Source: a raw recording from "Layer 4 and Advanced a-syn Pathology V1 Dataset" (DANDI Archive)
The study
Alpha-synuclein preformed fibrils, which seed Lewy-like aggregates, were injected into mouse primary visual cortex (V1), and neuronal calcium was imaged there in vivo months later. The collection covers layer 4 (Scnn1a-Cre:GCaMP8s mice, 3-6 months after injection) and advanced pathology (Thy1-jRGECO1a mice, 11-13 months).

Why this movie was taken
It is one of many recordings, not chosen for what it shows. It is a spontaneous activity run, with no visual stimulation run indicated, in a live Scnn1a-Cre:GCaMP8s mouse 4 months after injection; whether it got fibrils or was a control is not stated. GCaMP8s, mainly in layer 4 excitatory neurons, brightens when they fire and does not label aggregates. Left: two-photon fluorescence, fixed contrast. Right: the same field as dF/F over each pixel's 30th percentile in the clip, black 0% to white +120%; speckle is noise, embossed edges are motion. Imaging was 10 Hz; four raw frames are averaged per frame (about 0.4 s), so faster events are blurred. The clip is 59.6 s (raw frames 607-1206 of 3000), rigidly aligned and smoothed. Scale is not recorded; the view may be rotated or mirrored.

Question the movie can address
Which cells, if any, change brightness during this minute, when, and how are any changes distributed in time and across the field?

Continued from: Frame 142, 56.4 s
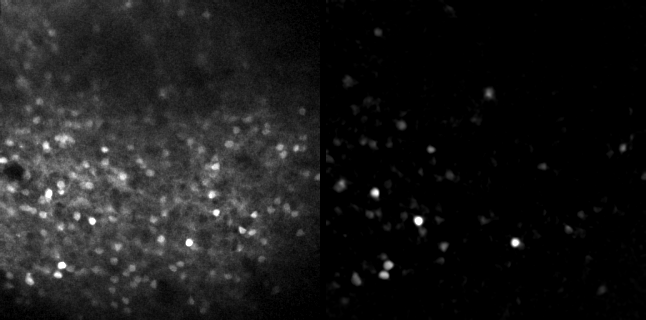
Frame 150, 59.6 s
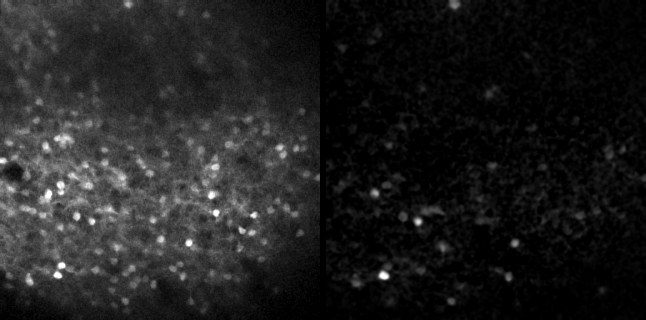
Layer 4 ends the minute with a few neurons starting and stopping independently, some of them the same cells that were active early on. The neuron intense since 52.0 s weakens from about 56.8 s and is modest by 59.2 s. This fall is slower than GCaMP8s decay alone, so its spiking probably tapers rather than stops at once, although the low diffuse signal until 57.6 s exaggerates the first part. The deeper vessel-side neuron holds until 58.4–58.8 s before dimming, while an elongated signal beside it persists from about 57.6 s, perhaps a dendrite or a slightly out-of-focus cell.

In the touching edge pair, both somata dim by 57.6 s. When the background recovers at 58.0 s, one stays weak while its partner rebounds and is the brightest cell by 59.6 s, so any shared drive does not hold them together. That partner is the far-margin neuron that fired for over 10 s from 7.6 s, and by 59.6 s its former long-active counterpart reappears as well. Their return suggests that a limited set of cells is repeatedly recruited, though two cells are weak evidence. A soma beside the long-active vessel-side neuron peaks at 57.6 s, and one far outside the band emerges by 59.2–59.6 s.

Diffuse signal flickers at 58.0–58.4 and 59.6 s, including in sparse tissue, so it is weak evidence for another volley.

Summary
Layer 4 excitatory neurons combine thalamic and recurrent input, normally restrained by local inhibition. Spikes let calcium in and GCaMP8s brightens; the signal fades as calcium is cleared.

Throughout this minute a small, changing minority of neurons is active. Some flash for about a second, while others stay raised for many seconds, probably through repeated spiking: a far-margin neuron is bright from about 8 to 19 s and fires again from 54.8 s, and another is intense from 52.0 s and tapers after 56.8 s. Some starts are tight: two adjacent neurons switch on within one frame at 7.6 s. Neighbours then often diverge, and no band-wide somatic discharge appears.

Four main neuropil rises stand out, at 27.6–28.0, 42.4–44.8, 50.4–51.2 and 53.2–56.0 s, the last the longest and strongest. Each peaks about 15–18% above rest on the vessel side and accompanies selected active somata. They are probably shared input, though movement, focus or light changes contribute. Field-wide dips near 33.6, 46.4 and 56.8 s lower the neuropil more than the contrast of steady somata, so they are probably not optical alone; quieter neuropil may contribute.

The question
The movie answers partly. It clearly shows scattered neurons changing brightness throughout the minute, mostly within the labelled band, with a few outside it. The number of raised cells is highest at the start and at 53.6–56.0 s. Firing is mostly asynchronous, with local groupings at the edge cluster (41.2–45.2 s), the far end (48.4–49.2 s) and the vessel-side edge (50.4–56.0 s).

How much of each diffuse change is neural is less certain. In mouse cortex, blood-vessel changes alone can alter two-photon fluorescence (PMC12119086). Another spontaneous clip from this mouse shows diffuse swings of similar size, so they are not peculiar to this minute. Averaging blurs fast events and spike order, the display limits hide how bright the strongest cells become, and the percentile baseline can hide steady firing. One recording of unknown treatment cannot link any of this to alpha-synuclein.

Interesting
First, neuropil rises leave many somata dark (27.6, 42.4, 54.0 s). Shared input may stay subthreshold in most neurons; in layer 2/3 of mouse V1, too, neuropil is much more coherent across space than cell firing (PMC5519560). Confidence is moderate for 27.6 and 42.4 s, when sparse tissue barely changes, lower for 50.4 s and for 53.2–56.0 s, when the tissue is least steady. Imaging thalamic axons with a second-colour indicator, plus a calcium-independent reference fluorophore and pupil and running records, would separate input, arousal, blood and motion.

Second, one edge neuron lights the same branches in repeated events (20.0, 27.6, 44.8, 50.4 and 52.0 s), and they fade proportionally faster than its soma. They are probably its dendrites, clearing calcium faster. Confidence is fairly high that they belong to it, moderate about the cause, because focus shifts could hide thin branches. Faster multi-plane imaging with sparse labelling would test this.

Third, a few mid-band somata are always bright yet mostly change little in dF/F; one still flashes at 28.4 s, so at least that cell responds. They may have high sensor expression, raised resting calcium or steady firing that the baseline absorbs. Confidence is high that they stay bright, low about the cause. Targeted electrical recording, calcium-independent lifetime or ratiometric measurement, and later staining for sensor level and phosphorylated alpha-synuclein could distinguish these.

